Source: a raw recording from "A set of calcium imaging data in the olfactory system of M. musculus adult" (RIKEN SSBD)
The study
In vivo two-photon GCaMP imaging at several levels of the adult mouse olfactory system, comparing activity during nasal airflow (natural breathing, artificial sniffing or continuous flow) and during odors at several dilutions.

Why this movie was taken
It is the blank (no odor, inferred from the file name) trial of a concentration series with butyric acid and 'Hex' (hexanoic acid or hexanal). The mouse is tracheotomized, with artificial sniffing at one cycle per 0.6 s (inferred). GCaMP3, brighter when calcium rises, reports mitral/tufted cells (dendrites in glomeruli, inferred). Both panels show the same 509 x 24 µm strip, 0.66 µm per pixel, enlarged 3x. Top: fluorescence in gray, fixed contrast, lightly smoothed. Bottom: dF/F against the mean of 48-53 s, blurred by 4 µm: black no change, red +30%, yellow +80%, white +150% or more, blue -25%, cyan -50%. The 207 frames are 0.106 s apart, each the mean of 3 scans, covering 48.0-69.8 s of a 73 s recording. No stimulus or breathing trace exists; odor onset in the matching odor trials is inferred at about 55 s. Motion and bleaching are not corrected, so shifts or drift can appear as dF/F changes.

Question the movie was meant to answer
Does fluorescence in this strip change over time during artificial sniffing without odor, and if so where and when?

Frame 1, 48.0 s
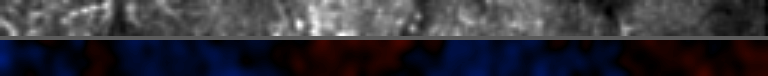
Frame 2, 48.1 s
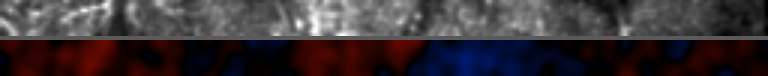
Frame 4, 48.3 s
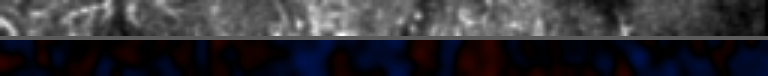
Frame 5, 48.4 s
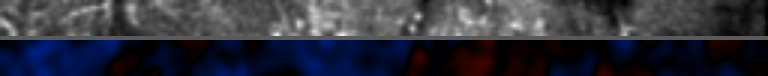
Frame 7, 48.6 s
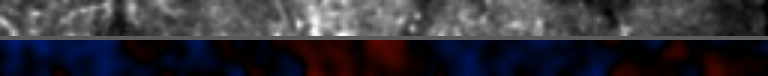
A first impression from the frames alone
Without odor, neighbouring glomerulus-like territories keep a sniff-period rhythm, each at its own fixed phase. Seen: mitral/tufted fluorescence cycles every 0.60 s for the whole trial. Relative to the fine-process dendrites, the far end peaks about 0.12 s earlier, the middle patch 0.06 s earlier, the neuropil across the first gap 0.02 s later, and the neuropil beyond the middle patch 0.2 s later. The order does not follow position along the strip, so a simple travelling wave or scan delay does not explain it, and the phase jumps at territory borders. At 48.1, 50.4 and 51.7 s the end dendrites and middle patch are up while the neuropil beyond is down. Known: some olfactory receptor neurons respond to airflow, and mitral/tufted signals can follow respiration in clean air (PMC3610170). Inference: each receptor channel may carry airflow at its own latency, giving the bulb a phase map before any odor arrives. A rigid tilt should give only in-phase or antiphase swings, although uneven, delayed deformation of the tissue could give intermediate phases.

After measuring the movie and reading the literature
Odor-free sniff rhythm has its own timing per patch
In one strip of one mouse's olfactory bulb, with no odor, neighbouring patches brighten and dim once per artificial sniff, each at its own stable moment of the cycle; this repeats in all five recordings opened but is very probably the central result of the paper this dataset comes from.

The deciding tests, stopping nasal airflow and imaging a calcium-insensitive marker, cannot be run on these files, so what follows shows a pattern and infers its cause.

In this odor-free trial mitral/tufted dendrites of one bulb strip brighten and dim once per 0.6 s. The rate is the same in five of five movies to about 0.2%, as expected of a pump (inference). Relative to the fine-process dendrites, the next territory lags by 0.024 s, the middle patch leads by 0.065 s, the neuropil beyond lags by 0.21 s and the far end leads by 0.12 s. The order holds in 12 of 12 windows. The observation is confirmed.

It repeats before odor in four of four other trials of the same strip: phase-map agreement is 0.88-0.95, against at most 0.54 for displaced maps. It is one mouse. The lagging territory is also less fixed than claimed, its lag running from 0.235 to about 0.34 s across trials.

Frame averaging and display cannot make it: a synchronous rhythm sent through the same steps gives delays of at most 7 ms. In-plane motion predicts under 0.1% modulation in the blank, where 3-15% is seen. A single in-phase or antiphase movement leaves 20-29% of the power unexplained in five of five movies. Biology argues for neurons: odor moves the lagging territory's phase by 0.24-0.29 s in three of three Hex trials and 0.14 s in the one butyric acid trial, while A, B, E and F move at most 0.055 s and nothing moves more than 0.022 s in the blank. Against this, phase borders match odor borders only for the large jumps; a blind test over all 11 phase steps passed in one of four trials. Axial motion is unlikely but not excluded.

The interpretation is partly supported. Territory-specific sniff locking is well supported. Airflow as the drive rests on prior work: in rats the slow bulb rhythm is absent without nasal flow (PMC3027679); residual odor remains possible here. A separate latency for each receptor channel is not shown. A near-antiphase territory may simply be inhibited at each sniff, since phasic suppression by clean-air inhalation is known (PMC6597857).

Nothing is claimed as new. The nearest opened paper, PMC7378796, reports sniff-locked glomeruli with preferred phases. The dataset itself matches Iwata, Kiyonari and Imai 2017, 'Mechanosensory-based phase coding of odor identity in the olfactory bulb', which I could not open. Its title, my memory of its abstract, and citing papers indicate this is its central result. A sound confirmation of a known finding, scored low.

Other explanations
1. In-plane motion: predicted at most 0.08% in the blank and 0.24% in any movie. <2%.
2. Axial focus motion: not measurable in one plane; would also scale with local brightness. Against: 20-29% quadrature power in 5 of 5 movies and odor-linked phase change confined to D/D2 in 4 of 4 odor trials, absent in 1 of 1 blank. Odor-recruited signal would, however, replace a motion signal in D too, so this argument covers the odor phase better than the resting one. About 5% as main cause.
3. Sampling, averaging or display: synchronous simulation gives at most 7 ms. <1%.
4. Hemodynamics or pulse: the map has abrupt steps; no separate channel to test it. About 2%.
5. Residual or ambient odor sampled at each sniff: not excluded. About 10-12%.
6. Intrinsic or centrifugal rhythm: stable rate in 5 of 5 movies argues against it; no flow-off test. About 3%.
7. Receptor-specific latency versus bulb inhibition as the source of phase differences: undecided; I favour a mixture with inhibition important in D.

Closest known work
Nearest opened: PMC7378796 (passages): sniff-locking and preferred phases of OSN glomeruli and of mitral and tufted cells; differs in cell- and population-level analysis under natural breathing. What this movie adds beyond it is a side-by-side phase map in one strip, which Iwata et al. 2017 (no PMC id found, not opened) very probably already reports; nothing is claimed as new.
PMC13116878 (opened): glomerulus-specific basal activity partly driven by airflow; steady levels, not phase.
PMC3610170 (opened): M/T fluorescence follows sniffs in clean air, argued not to be movement or hemodynamics; treated as a global signal.
PMC6597857 (opened): clean-air inhalation excites 22 of 231 superficial tufted cells and suppresses others phasically; supports mixed polarity; artificial inhalation at 0.25 Hz, single cells.
PMC3027679 (opened): deodorized nasal airflow entrains rat M/T cells and slow LFP; slow rhythm never seen with airflow off; no spatial map.

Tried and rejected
Phase_cross_correlation failed on an argument error after the blank's window analysis; replaced by a gain-plus-shift fit with a planted control. Rejected: in-plane motion, a single in-phase/antiphase mode, gradient-driven modulation, chance map agreement, repeated or saturated frames, averaging/display artefact, high-pass artefact. Weakened: the claim that phase borders in general match odor borders; the blind 11-step test was significant in only 1 of 4 trials at P<0.05. Pooling odor trials over the whole recording mixes resting and odor phases in D, so replication used pre-odor data. Short-window frequency differences (1.658-1.674 Hz) were not interpreted. Slow swings in the blank (A up at about 57-64 s) were not pursued.

